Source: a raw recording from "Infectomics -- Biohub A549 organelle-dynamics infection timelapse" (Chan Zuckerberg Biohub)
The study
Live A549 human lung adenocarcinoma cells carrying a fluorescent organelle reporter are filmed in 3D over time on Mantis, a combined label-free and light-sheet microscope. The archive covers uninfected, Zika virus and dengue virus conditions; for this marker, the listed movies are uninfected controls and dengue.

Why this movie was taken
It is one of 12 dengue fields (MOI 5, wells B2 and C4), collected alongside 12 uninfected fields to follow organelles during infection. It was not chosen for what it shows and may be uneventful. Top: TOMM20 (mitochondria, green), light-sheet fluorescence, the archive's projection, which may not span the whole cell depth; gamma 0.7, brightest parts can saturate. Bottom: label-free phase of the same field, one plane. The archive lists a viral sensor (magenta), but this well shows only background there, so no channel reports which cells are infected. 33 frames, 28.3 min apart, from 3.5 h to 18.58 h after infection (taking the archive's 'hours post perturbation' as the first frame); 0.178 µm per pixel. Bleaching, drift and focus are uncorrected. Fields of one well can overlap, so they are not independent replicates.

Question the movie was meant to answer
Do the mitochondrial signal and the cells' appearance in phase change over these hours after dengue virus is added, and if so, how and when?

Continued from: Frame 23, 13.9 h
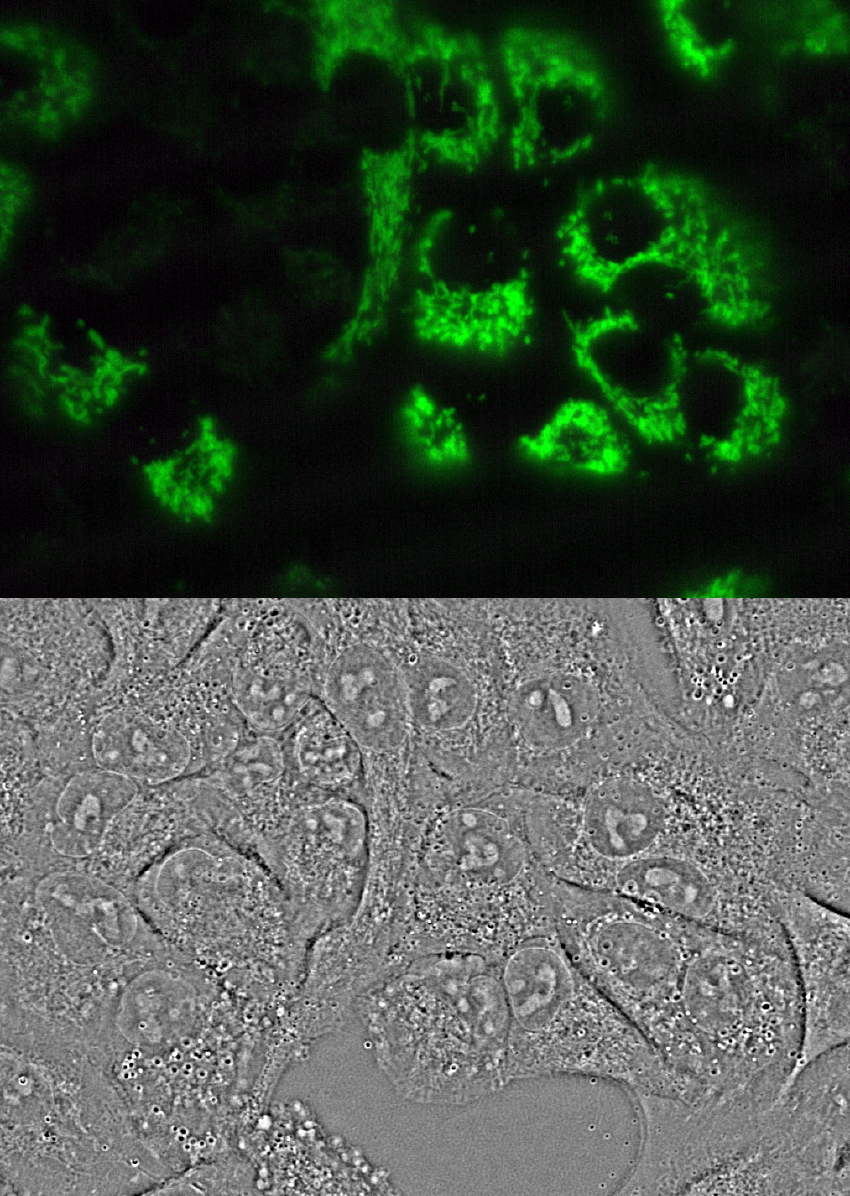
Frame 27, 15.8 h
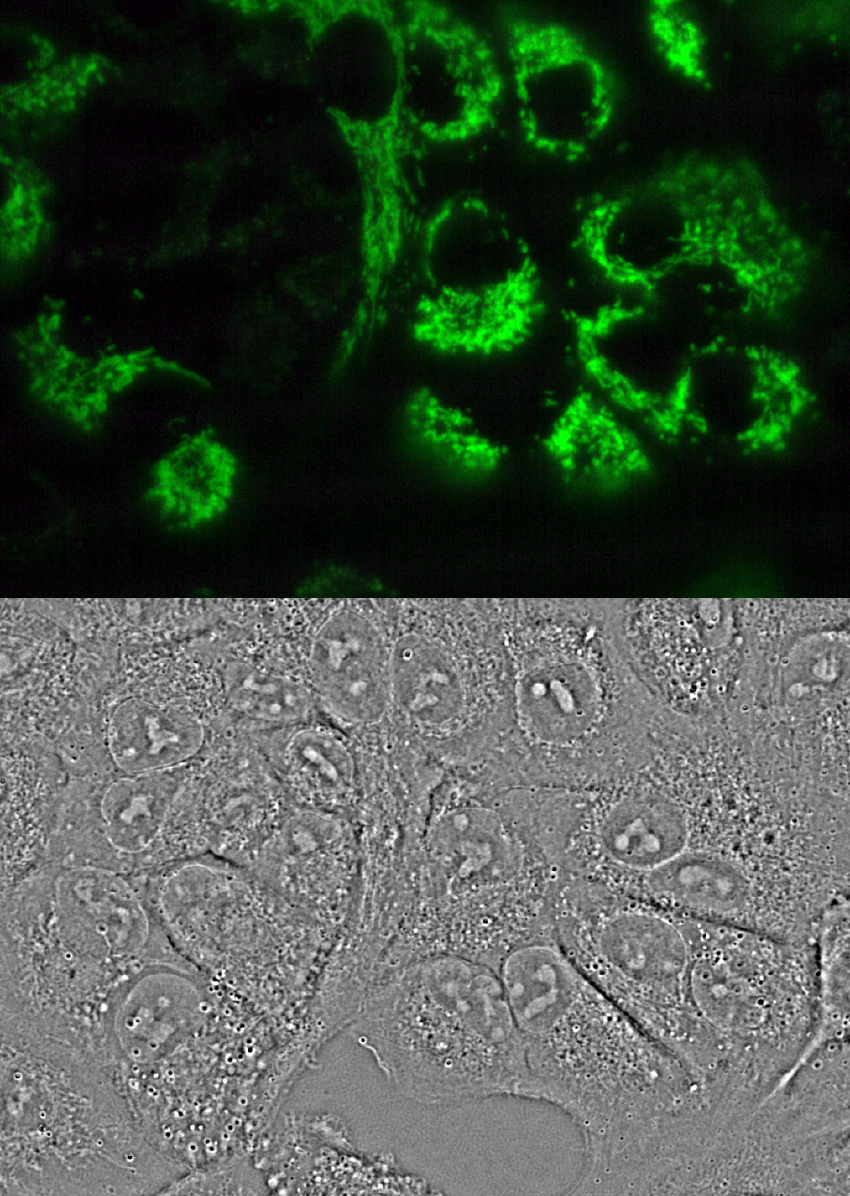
The sheet continues to flatten and seal, and the recently divided cells settle into it. At the gap, the slower daughter loses most of its remaining surface beads and its granules spread through a thinner cytoplasm. The mirror symmetry begins to break: its mitochondria slide from the outer side toward the gap-facing margin beneath its nucleus, while its sister's stay on the outer side and progressively fill the clear region beside the nucleus by 15.8 h. Real infilling, or a stable centrosome–Golgi zone leaving the sampled depth, could each explain that. Several poorly labelled cells inside the sheet also lose sharp borders, and the opposite edge advances into the gap. Contraction is still local: one cell at the right margin, already tailed at 13.9 h, gains a more beaded border by 15.8 h.

In the cell beside the recent divisions inside the sheet, long tubules run along its extended arm, probably on aligned microtubules. The central cell's perinuclear arc fades at 14.3–14.8 h and returns as a fuller ring, so depth probably explains it. There is no sustained, shared fragmentation or elongation.

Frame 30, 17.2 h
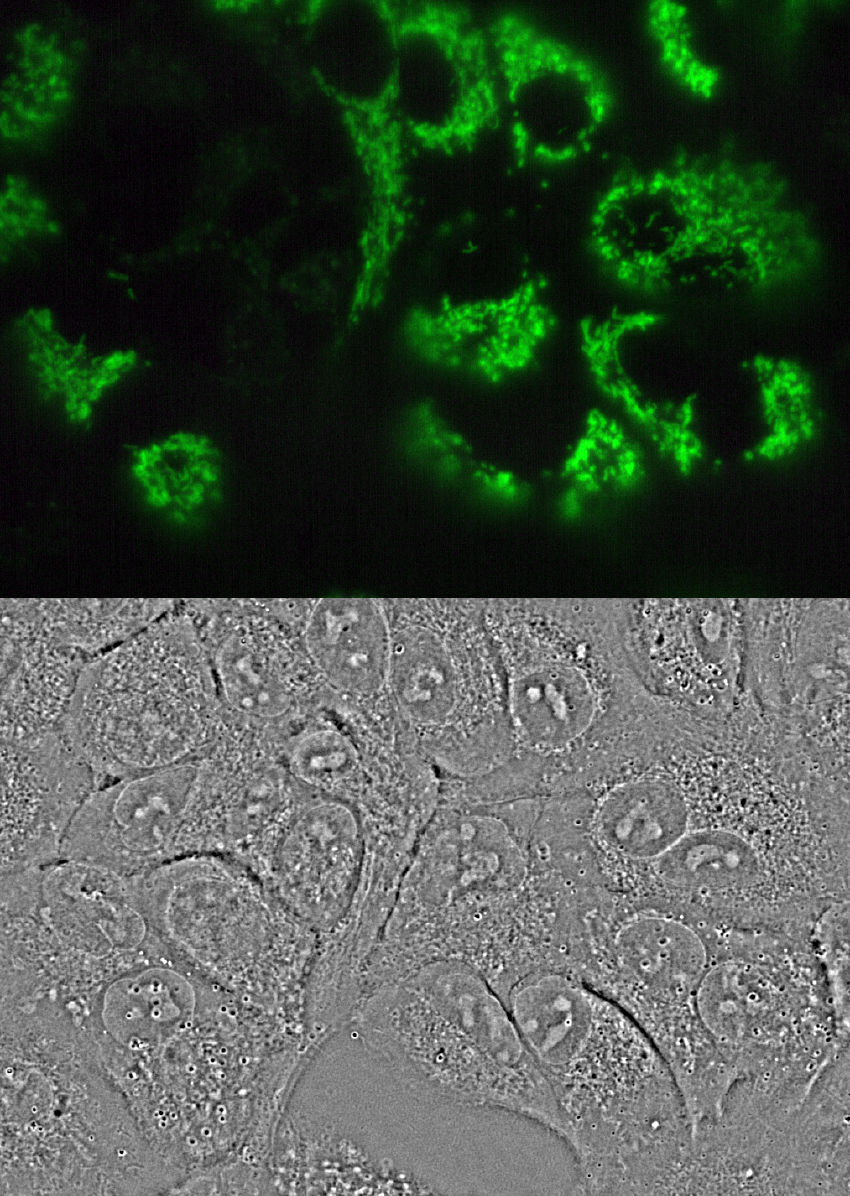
Two poorly labelled cells left of the gap are probably entering mitosis while most of the sheet stays flat. Near the top, one still has a clear nucleus with a branched nucleolus at 16.7 h; by 17.2 h its borders sharpen around an enlarged, grainy nuclear region with no distinct nucleoli. Below it, the large cell that contracted at 7.3 h lost its clear nucleoli by 16.2 h and holds a big, grainy nucleus at 17.2 h. Prophase, with chromatin condensing and nucleoli disassembling, would look like this, though neither condensed chromosomes nor rounding is resolved and a focus shift could also blur nucleoli. Meanwhile, the dark border over the cell pair beside the daughters relaxes, so contraction remains local.

The slower daughter's mitochondria now lie mainly on the gap-facing side of its nucleus. The faster daughter's reopen around a clear centre by 16.7 h, which suits a lasting centrosome–Golgi zone passing in and out of the sampled depth, although a vacuole remains possible.

The central cell loses its upper arc by 16.2 h, then shows short rods over its nucleus, as more tubules cross the binucleate cell's nuclei. Such parallel changes suggest a shifted sampling depth. Long tubules persist elsewhere, so no shared dengue effect is evident.

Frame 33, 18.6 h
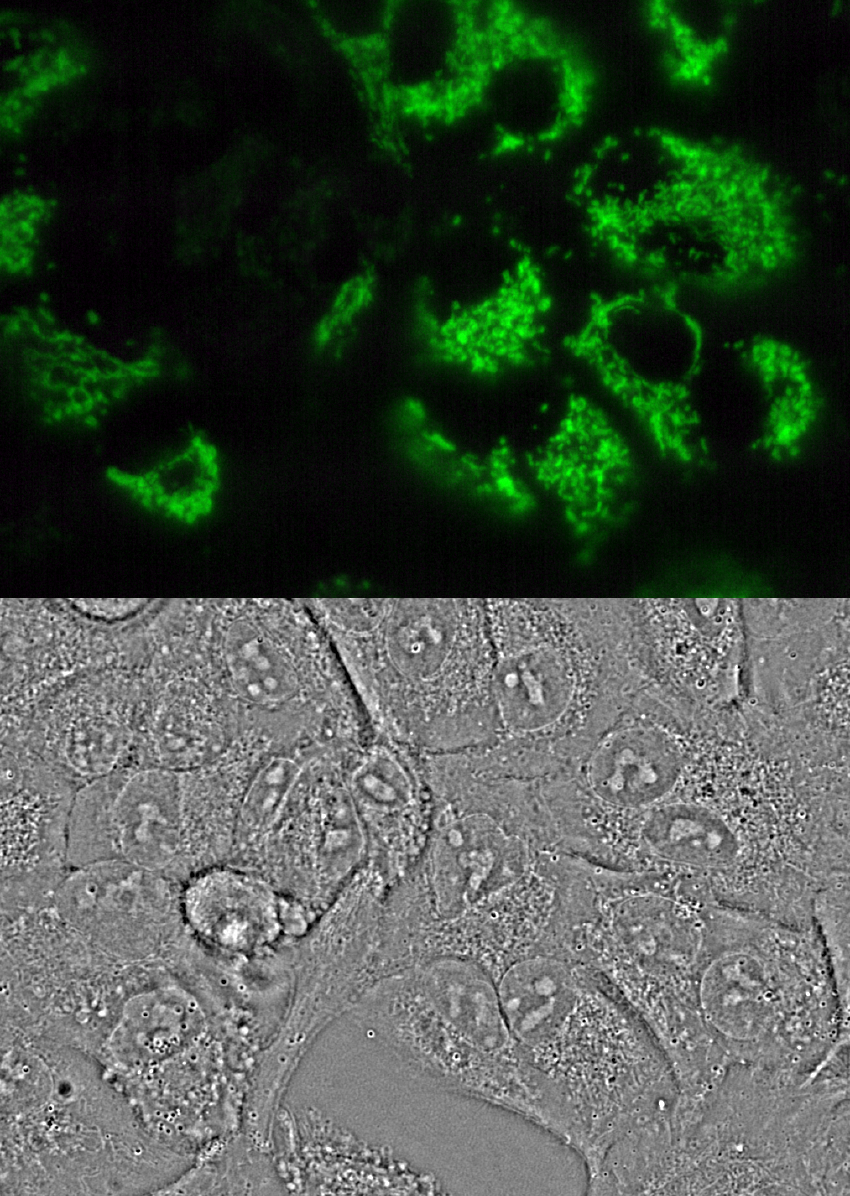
Two poorly labelled cells inside the sheet now go through mitosis. The upper cell, whose nucleoli had faded, is a sphere at 17.6 h, a pair at 18.1 h and two flattened daughters with nucleoli by 18.6 h. The lower cell, also grainy, rounds by 18.1 h on retraction fibres, then becomes a smaller, dense body with a blebbed lobe. Cytokinesis with one daughter out of plane is possible, as is mitotic death; the movie ends before this resolves.

In the labelled cell with the long arm, mitochondria thin sharply mid-arm at 17.6 h, vanish there by 18.1 h and leave an isolated distal group. A granular, crowded neighbour moves across the arm as this happens, so it may squeeze, lift or cover it; whether the cell is still continuous is not visible. Thin tubules now ring the nucleus of the once-oval cell beside the faster daughter, whose own clear centre fills again; depth may contribute to both.

Mitosis continues and tubules coexist with short pieces, so this field shows no shared, sustained dengue effect by 18.6 h. With infected cells unidentified, a cell-specific effect cannot be excluded.

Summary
This epithelial sheet spreads, contracts and divides, and its mitochondria follow cell shape. TOMM20 marks an outer-membrane network, probably positioned along microtubules around the nucleus, leaving thin margins nearly empty. A rounded, beaded cell at the gap respreads from 3.5 to 6.8 h, extends a lamella and gathers mitochondria behind it. It rounds by 11.0 h, when its network appears as short pieces around a clear centre, and by 11.5 h has split into two daughters that share the mitochondria. The daughters flatten, at first with their mitochondria on opposite outer sides; from about 15.8 h the slower one's mitochondria slide to its gap-facing side.

Poorly labelled neighbours also divide: two daughter bodies appear at 10.6 h, at 12.9 h and at 18.1 h, and each pair regains nuclei with nucleoli. Another mitotic-looking cell is blebbing at the end. Contraction elsewhere is local and often reversible, while the sheet narrows the gap. The binucleate cell persists throughout; its changing tubule pattern probably reflects sampled depth as well as real remodelling.

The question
Partly. Mitochondria and phase appearance both change, but cell by cell, through spreading (3.5–6.8 h), local retraction (7.3–7.7 h), mitosis (10.1–13.4 and 17.2–18.6 h) and daughter flattening (12.0–15.8 h). I see no sustained, shared fragmentation, elongation, collapse or cell loss: tubules and short pieces coexist at 3.5, 15.8 and 18.6 h, and interphase nuclei keep their nucleoli. Two uninfected fields of the same experiment behave alike: cells spread into gaps, round and divide, and in one, mitochondria also look short and blob-like by 17–18.6 h. None of the changes here is therefore distinctive of dengue.

The movie cannot rule out an effect in some cells, because it does not identify infected ones. In a dengue field that carries the viral sensor, the sensor moves from cytoplasm into most nuclei between about 7 and 15 h; if that reports infection, many cells here may be infected too, but that is another well and I saw no uninfected sensor cells. Other fields of this well contain blebbed, fragmenting cells, already at 3.5 h and again late, which I did not see in the two uninfected fields; so few fields cannot attribute that to virus. Varying depth and uncorrected bleaching limit judgements about network shape and brightness, and later effects would fall beyond 18.6 h.

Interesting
1. The two gap daughters hold their mitochondria on opposite outer sides from 12.5 to about 14.8 h, but only the faster keeps that position; the slower one's shift to the gap-facing side by 16.7 h. The early symmetry could reflect centrosome and Golgi position inherited from division, or simply where cytoplasm is thick, and the later shift could follow spreading toward the gap. The pattern is clear, but it is one pair and the cause is a guess. Label centrosomes, Golgi and microtubules, and image the full depth across many sister pairs.

2. The long-armed cell loses its mid-arm mitochondria between 17.2 and 18.1 h, leaving an isolated distal group by 18.6 h as a granular neighbour crosses the arm and another cell rounds beside it. Crowding may squeeze, lift or cover the arm. The gap in signal is clear, but true separation is uncertain. A membrane label, full-depth stacks and local photoactivation of matrix GFP would test continuity.

3. The lower mitotic-looking cell becomes small, dense and blebbed by 18.6 h. It may be dying in mitosis or dividing with one daughter out of plane; the neighbour that divided at 10.6 h blebbed strongly too and went on to form nuclei. I am unsure which. Longer filming with chromatin and caspase reporters would decide; an infection reporter and matched uninfected fields would test any dengue link.

